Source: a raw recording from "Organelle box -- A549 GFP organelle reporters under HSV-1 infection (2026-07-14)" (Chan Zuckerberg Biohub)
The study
Live A549 human lung adenocarcinoma cells, each well carrying one GFP-tagged organelle marker, were left uninfected or infected with mCherry-tagged herpes simplex virus 1 (HSV-1) at MOI 3 and imaged on a spinning-disk confocal every 3 h.

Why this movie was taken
It is one field of many in a survey of organelle reporters with and without infection; it was not chosen for what it shows and may be uneventful. This is infected well D2; other movies with this marker include uninfected wells. Top left: GFP-tagged EDC4, listed as a P-body marker. That name is doubtful: the pattern matches ATG101 (autophagosome formation sites) on other plates, so lines may have been swapped. Top right: label-free phase. Bottom left: viral mCherry, which reports infected cells. Bottom right: Hoechst (DNA). Six frames, at 0, 3, 6, 9, 12 and 15 h after virus was added; 0.351 µm per pixel. GFP is a maximum projection that may not span the cells' whole depth; the other panels are single planes. Display has gamma 0.7 and fixed contrast; bright parts can saturate. Bleaching, drift and focus are uncorrected. Cells can move, divide or detach unseen between frames.

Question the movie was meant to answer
Do the GFP pattern, cell shape, nuclei and viral mCherry signal change over 15 h after virus addition, and if so when and in which cells?

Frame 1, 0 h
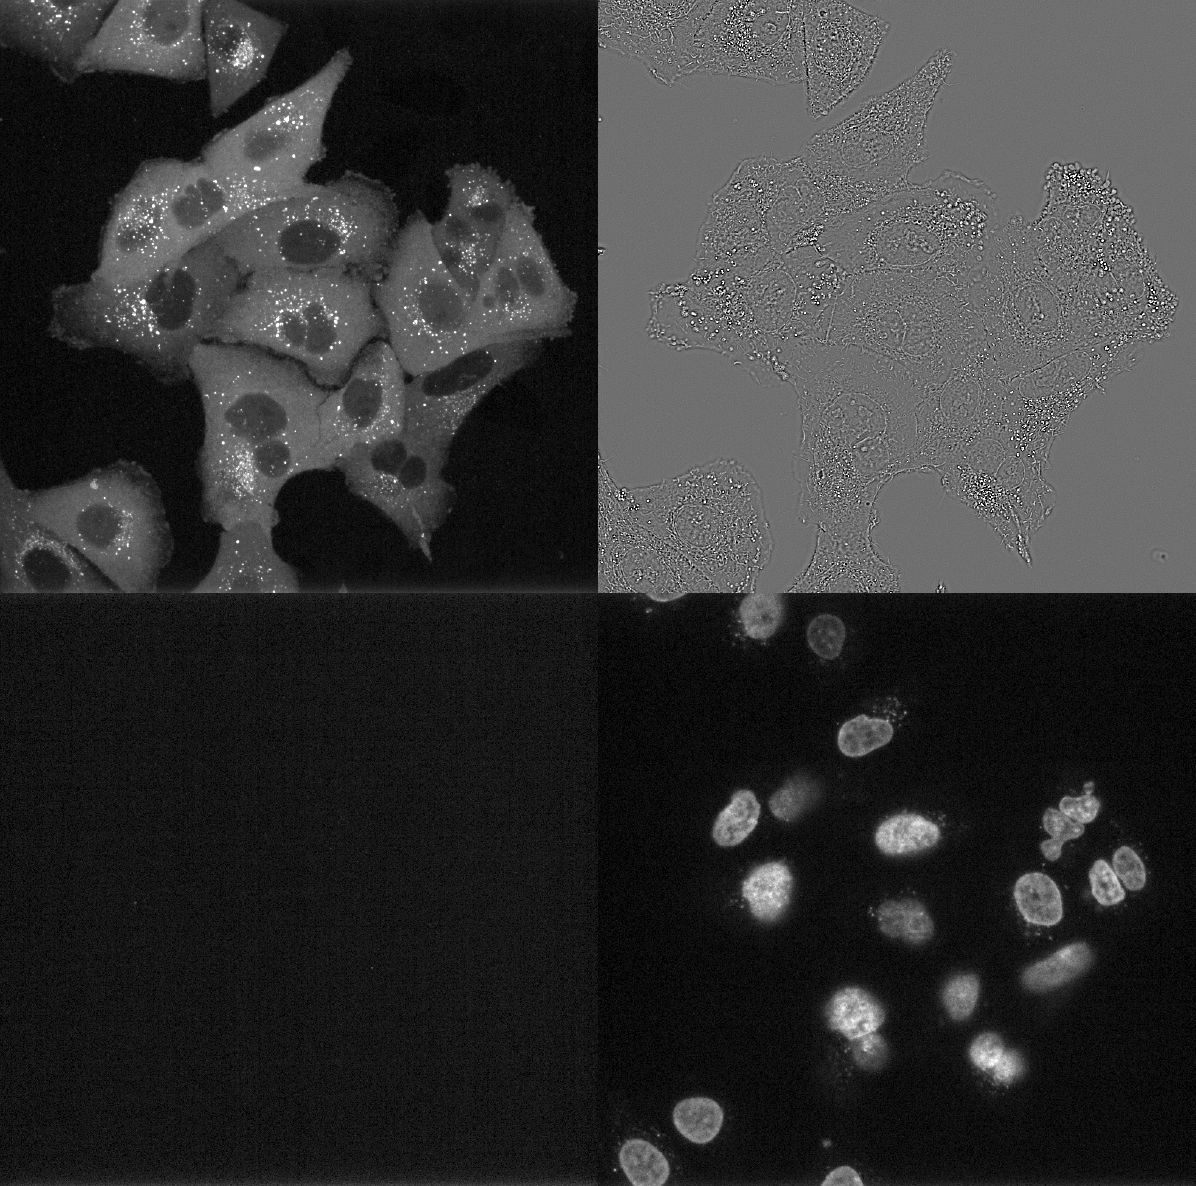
These A549 cells, a lung adenocarcinoma line, form a flattened epithelial island that is about to show how HSV-1 remodels its host. In other work, incoming capsids travel along microtubules to nuclear pores and release their DNA. Viral genes are then expressed in waves, while host mRNA is degraded and the nucleus is reorganised around replication compartments. Viral mCherry is still at background in every cell, as expected before viral genes have been expressed, so this frame serves as the baseline; it cannot show which cells have already taken up virus.

The tagged protein exists in two pools: a diffuse cytosolic pool, largely kept out of nuclei, and many bright puncta, often crowded on one side of the nucleus. EDC4 would mark P-bodies, where mRNA is decapped; ATG101 would mark sites where autophagosomes start to form. The numerous, perinuclear puncta do not settle which, so I will call them GFP puncta.

The cells are spread and adherent, with ruffled free edges and granules, probably vesicles or lipid droplets, in phase. Hoechst shows textured interphase chromatin and no mitotic figures. Several cells already have paired or lobed nuclei, probably from the line's faulty divisions, so these shapes cannot later be credited to infection. Faint Hoechst specks beside some nuclei may be dye held in lysosomes.

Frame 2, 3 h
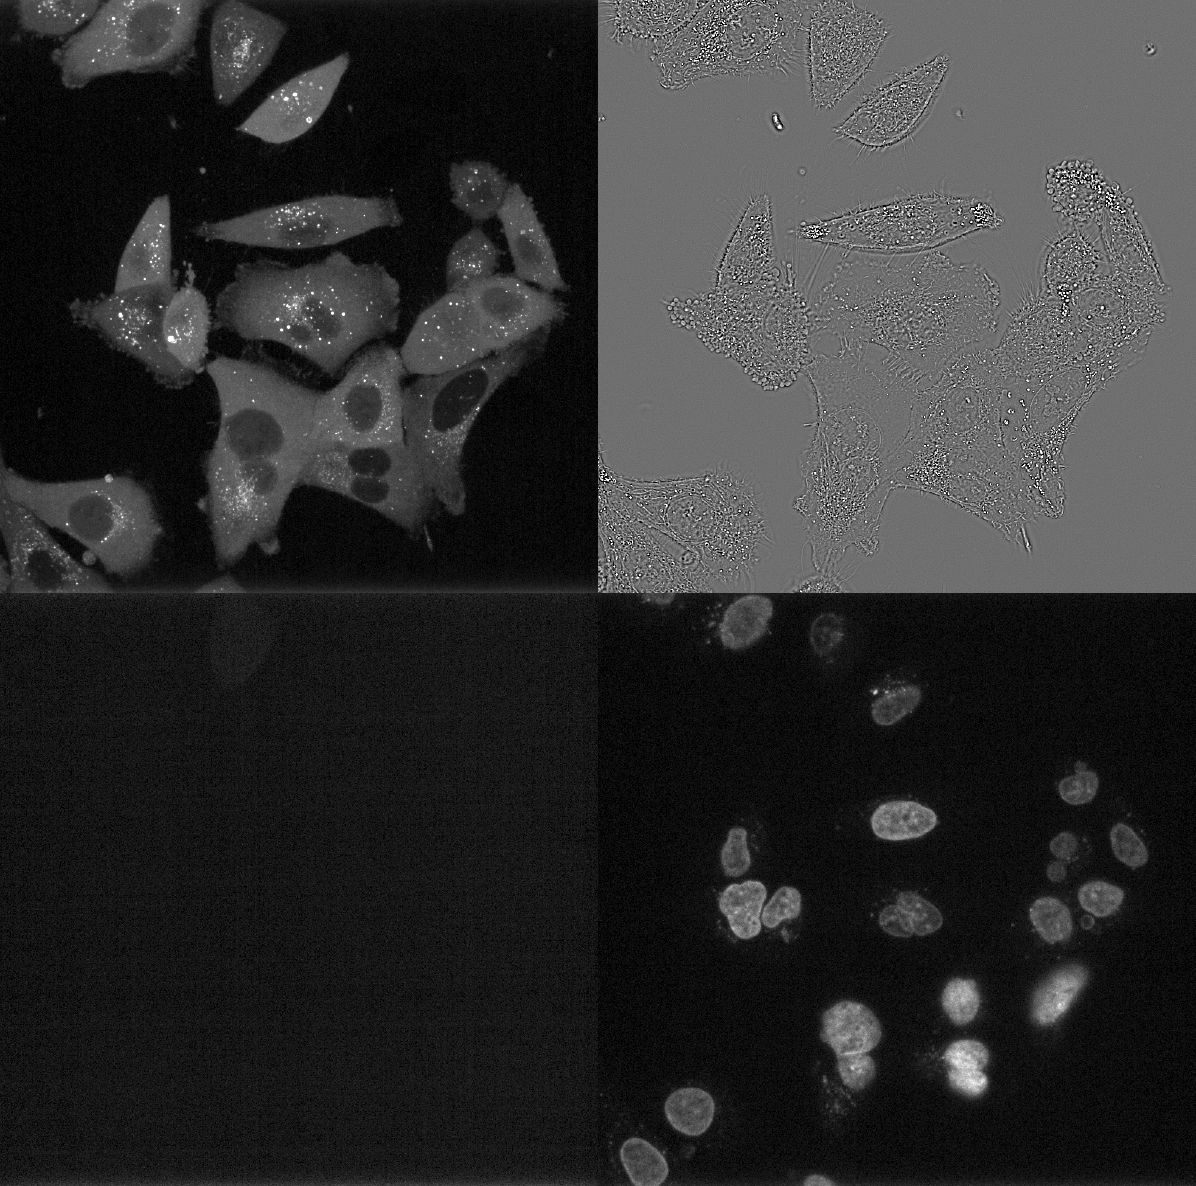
The upper part of the island is losing cell–cell contact and spread area. Several cells have pulled in to spindle or compact shapes, leaving gaps and thin retraction fibres where they had adhered, while cells in the lower part stay broad and joined; cell cover falls from about 50% to 38% of the field. This suggests that actomyosin tension now exceeds adhesion in the retracting cells. Uninfected wells imaged on the same schedule keep spreading over these hours, so the imaging itself is an unlikely cause and early infection is the better explanation. It would be early, however: in HSV-1-infected HeLa cells visible cytopathic change began at 8–10 h (PMC6249643), so a stress particular to this well cannot be excluded.

Viral mCherry is just above background in one cell near the top, probably the first detectable viral expression here. That cell has changed shape little, whereas strongly retracted cells show no mCherry. Reporter level therefore does not track shape yet, though mCherry needs time to accumulate and mature.

GFP puncta persist in both spread and retracted cells. The weaker nuclear shadow in compact cells probably reflects cytoplasm projected over the nucleus, rather than nuclear import. Hoechst shows no clear replication-compartment pattern.

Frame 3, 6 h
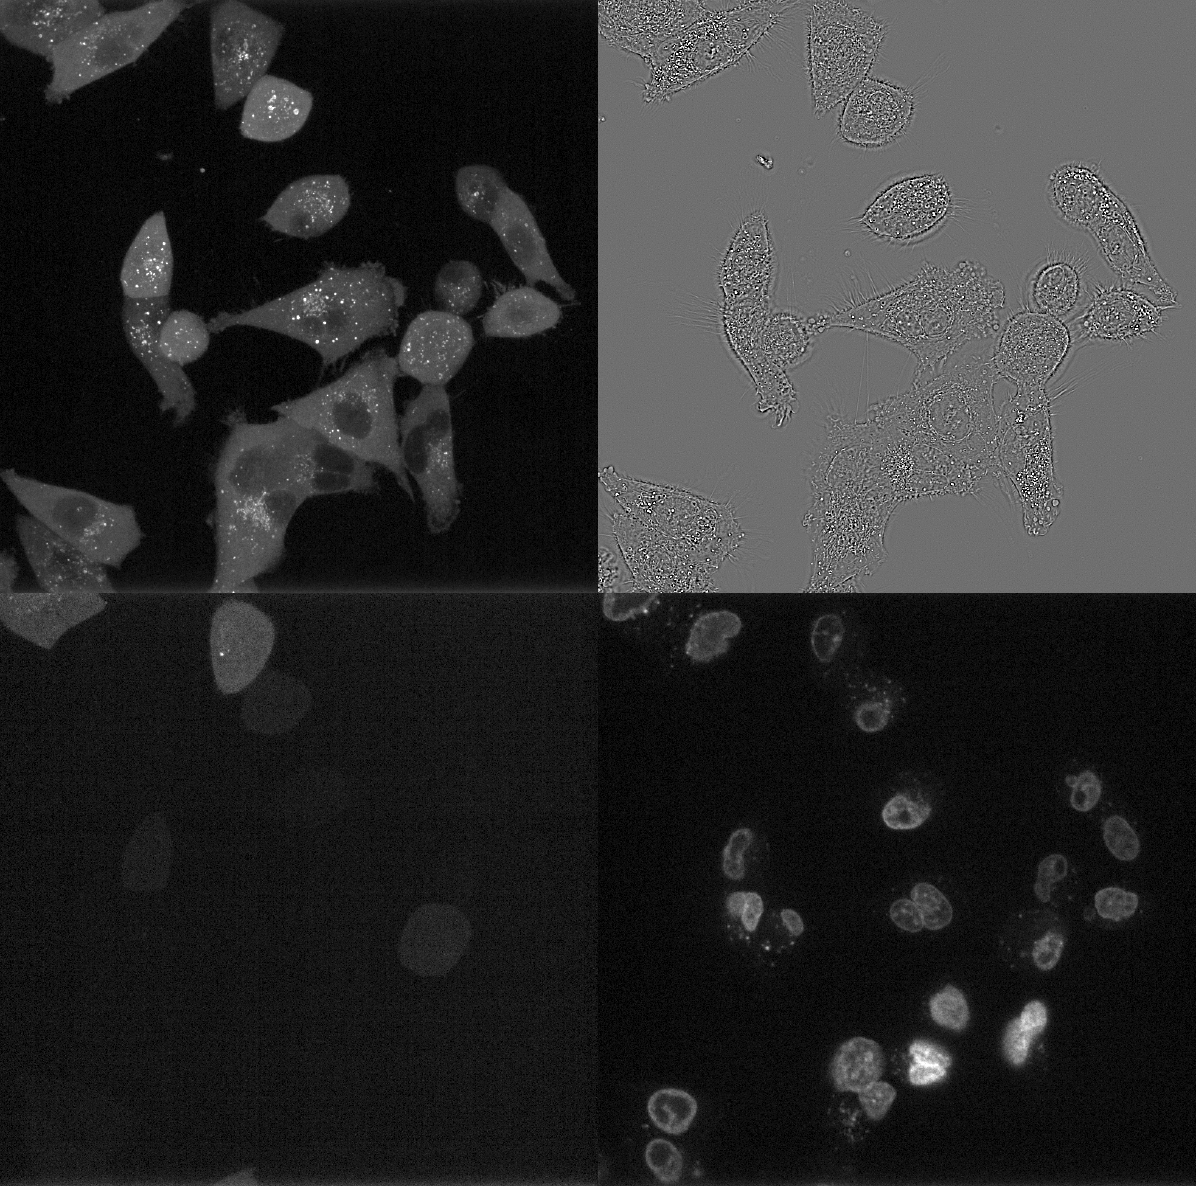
HSV-1 infection is now advancing through the cells at different rates. The cell that was barely mCherry-positive at 3 h is clearly brighter, with one small bright focus, confirming real viral expression. A second strongly positive cell lies at the top edge, and its mCherry stops sharply at the border with an adjoining dark cell that also holds more diffuse GFP, so the two cytoplasms are still separate. Several compact cells show faint mCherry, and the still-spread pair at the lower left is just above background. The cells of the lower central cluster remain dark.

Retraction is now widespread, leaving cells over only about 29% of the field. Some faintly positive cells had retracted before any signal, but cells that are still dark have contracted too, so shape does not report viral expression. The brightest cell itself stays angular.

Most nuclei have become smaller in outline since 3 h, as expected when cells pull in. Several are ring-like, with Hoechst at the rim around darker interiors: the brightest top cell, some faint compact cells and, most sharply, a still-spread lower-left cell whose mCherry is barely detectable. Expanding viral replication compartments probably push host chromatin outward, and this can apparently begin before much reporter has accumulated, though nucleoli and the focal plane may contribute. The lower central cluster keeps filled, textured nuclei.

GFP puncta persist in most cells, infected ones included. Brighter diffuse GFP in some rounded cells may reflect greater thickness, so no specific response of the tagged protein is established.

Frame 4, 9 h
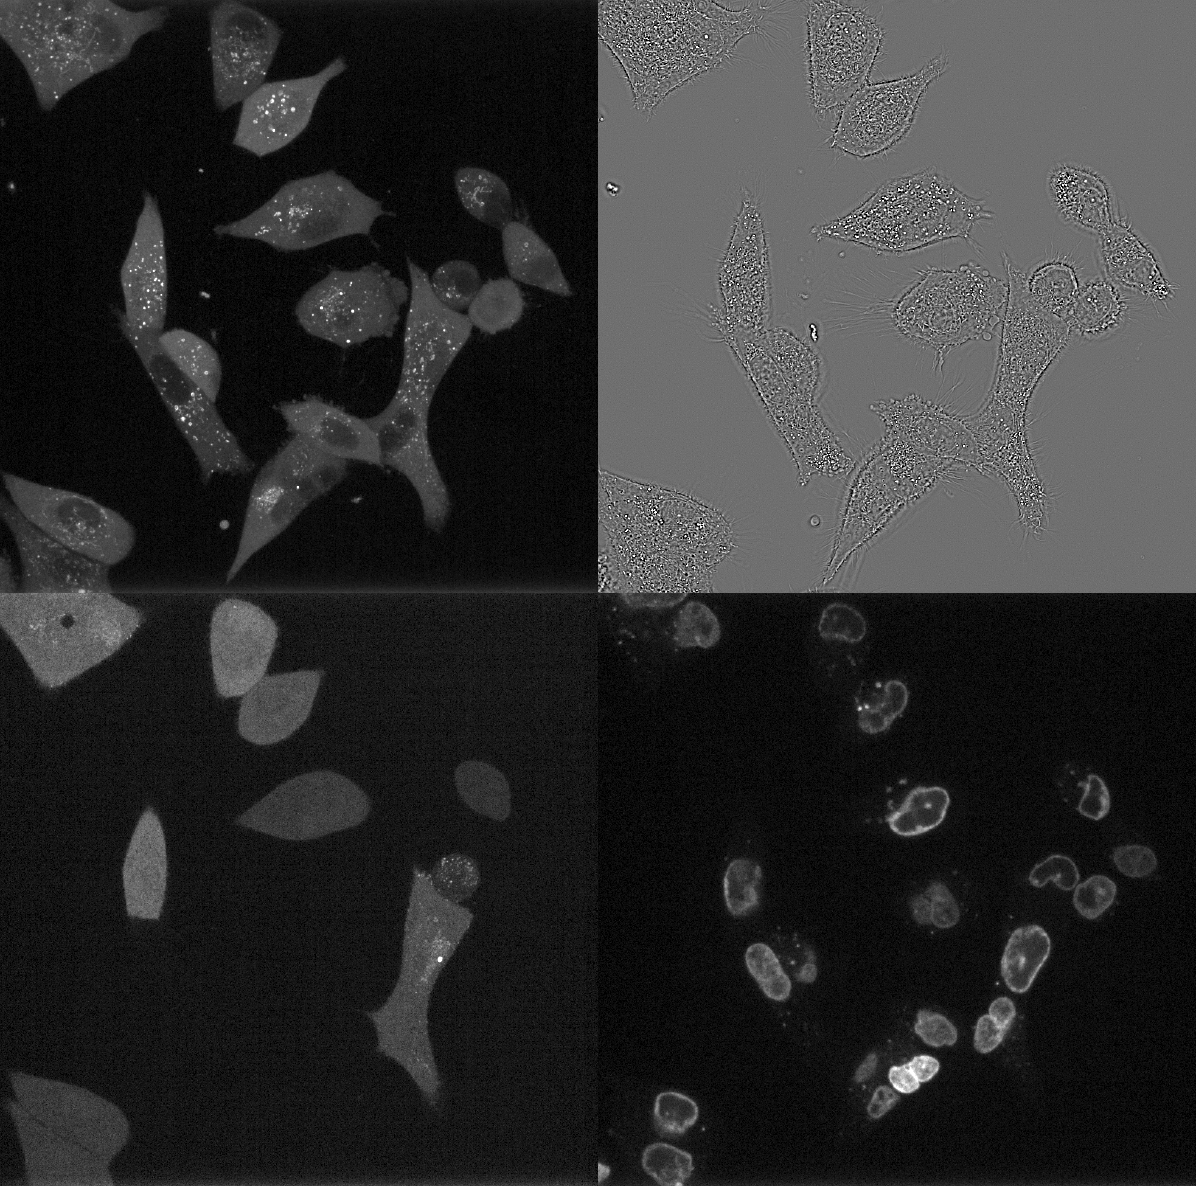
Infected cells now appear to fuse with dark neighbours in two places, while HSV-1 gene expression rises through much of the population. At the top left, the strongly positive cell and its adjoining dark cell have become one: their border is gone, mCherry runs at a similar level across both nuclei and the step in diffuse GFP has disappeared. On the right, the round positive cell and the dark cell with paired nuclei below it are replaced by one long, stretched body in which continuous mCherry surrounds a large nucleus and the paired nuclei. Cytoplasmic mixing through viral fusion glycoproteins on the infected cell surface would explain this; overlap is less likely because no internal border remains, but the events themselves fell between frames. At the lower left, by contrast, two touching positive cells keep a border.

Other faint cells have brightened strongly, including the lower-left pair. The central ruffled cell, the lower central cluster, the long cell and its round neighbour remain negative.

Rounding proves partly reversible: several positive cells re-extend, while the negative lower cluster narrows. In re-extended cells, nuclei have enlarged, many with Hoechst concentrated at the rim, supporting growing replication compartments, although flattening may also contribute.

mCherry forms puncta in a small round cell and brighter patches over a nucleus in each fused body, perhaps viral assemblies or, outside nuclei, endolysosomal material. GFP puncta persist in positive and negative cells alike, showing no infection-specific change.

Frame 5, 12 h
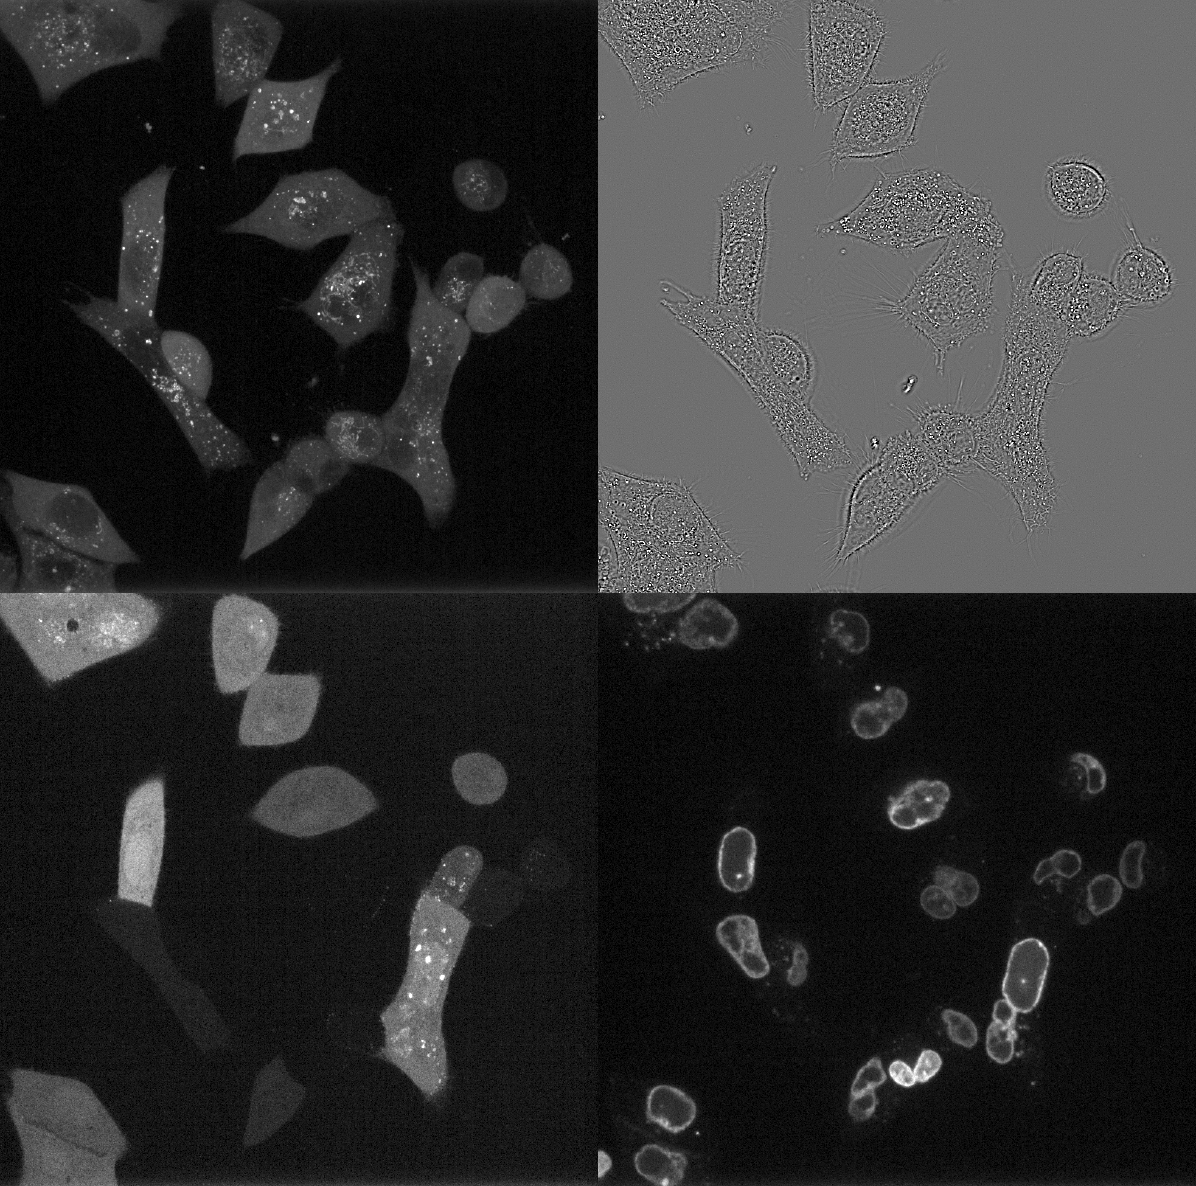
HSV-1 is amplifying its gene products in established infections while late cells join in. mCherry roughly doubles in the upright spindle cell and in the stretched right-hand body. It has also become faintly detectable in the long cell attached below the upright one, in a tapered cell of the lower cluster, in the cell beside that cluster and in two compact cells at right. These could be slow initial infections or spread from neighbours. The central ruffled cell's interior still has no clear signal, though a few mCherry dots lie along its edge.

Nuclear remodelling continues: the spindle cell's nucleus and the newly positive long cell's nucleus have stronger Hoechst rims around darker interiors, consistent with replication compartments displacing chromatin. The two compact right-hand cells also have sharply rimmed nuclei although their mCherry is only just visible, so chromatin displacement can be well advanced while reporter is low. The dark central cell keeps filled nuclei.

In the upright cell mCherry has become brighter over the nucleus than over the cytoplasm. In the stretched body mCherry foci have multiplied, many of them over its nuclei, favouring nuclear viral assemblies there; others could be endolysosomal deposits. Its sharp brightness step against the small upper neighbour shows no free mixing there, unlike its continuous signal around the paired nuclei below, which still fits fusion.

The cells that round up now are positive or only just so, while the dark central cell stretches until it touches the lens-shaped cell. GFP puncta persist in most cells and cluster beside the nucleus in the central cell, but they have become sparse in the tapered cell.

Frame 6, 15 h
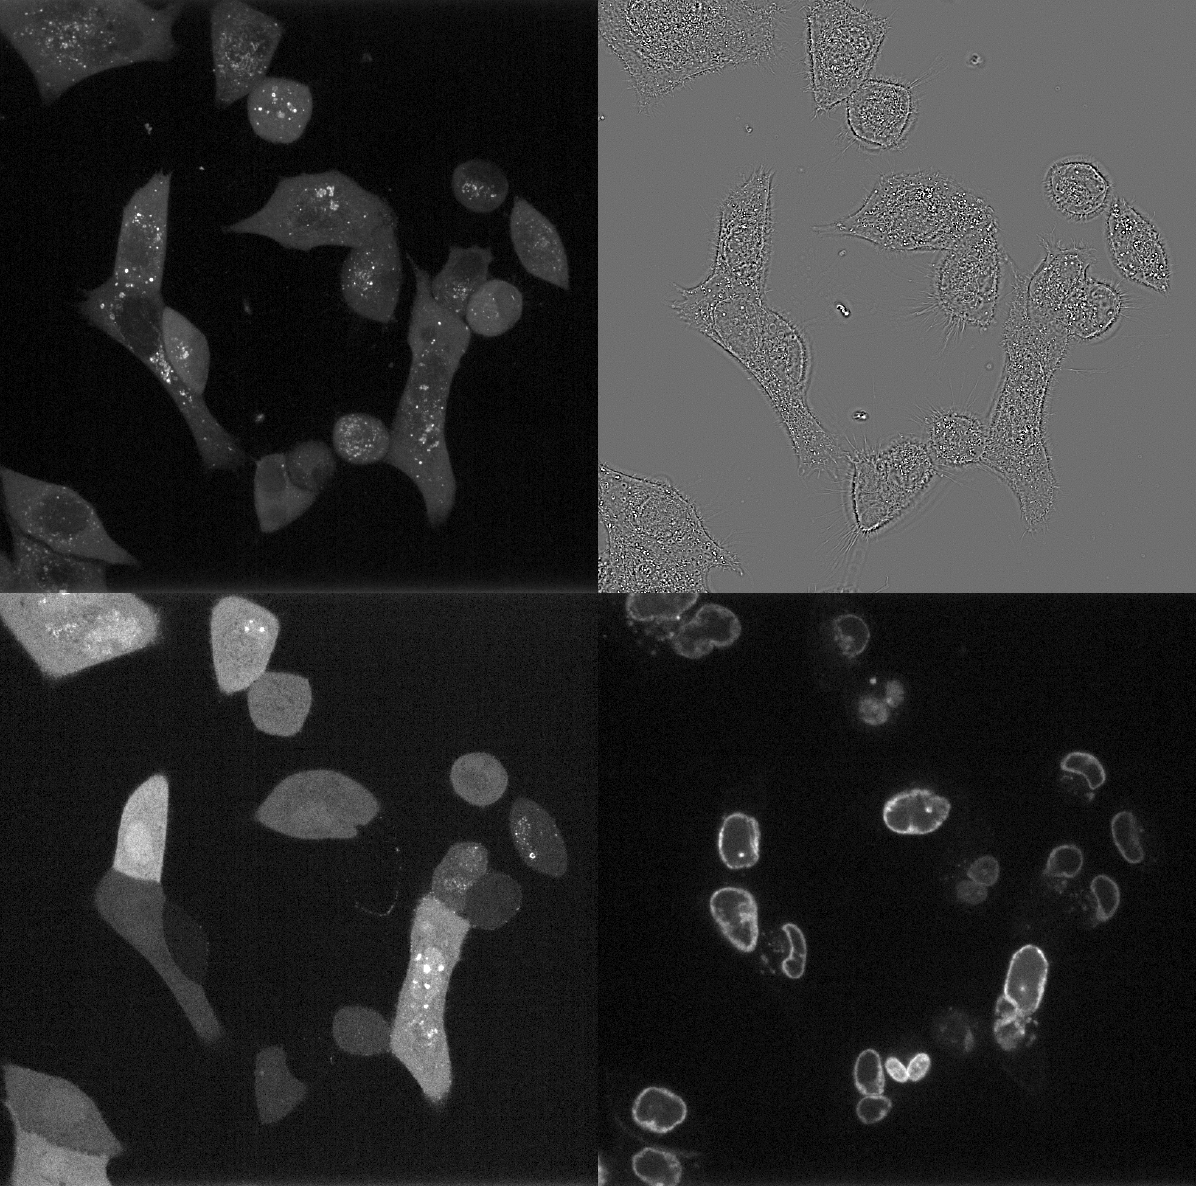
HSV-1 gene expression keeps rising in the late-infected cells. mCherry has risen in the long cell, in the small cell on its flank (still faint), in the round cell beside the lower cluster and in the two right-hand compact cells. One of these has re-extended into a spindle with bright mCherry foci. The central cell's interior stays dark, but a beaded mCherry line follows its edge, perhaps virions or tagged debris from neighbours on its surface.

mCherry stays brighter over the nucleus than over the cytoplasm in the upright cell and has become more so in the stretched right-hand body, about 1.7-fold, with some foci there; the long cell and the new spindle show the same bias. The tagged product therefore probably accumulates in nuclei, and nuclear viral assembly is plausible. The flank cell's nucleus has gained a clear Hoechst rim although its mCherry is only just detectable, again placing chromatin displacement early relative to the reporter. The lens-shaped cell's nucleus has fewer chromatin partitions, as if replication compartments were merging, though the focal plane could contribute.

Shape still does not follow infection: a positive upper cell has rounded and the dark central cell has contracted. GFP puncta persist in most cells. The positive tapered cell of the lower cluster has hardly any left, but most of its loss came before this frame and its dark neighbour also has very few, so a viral effect is not established.

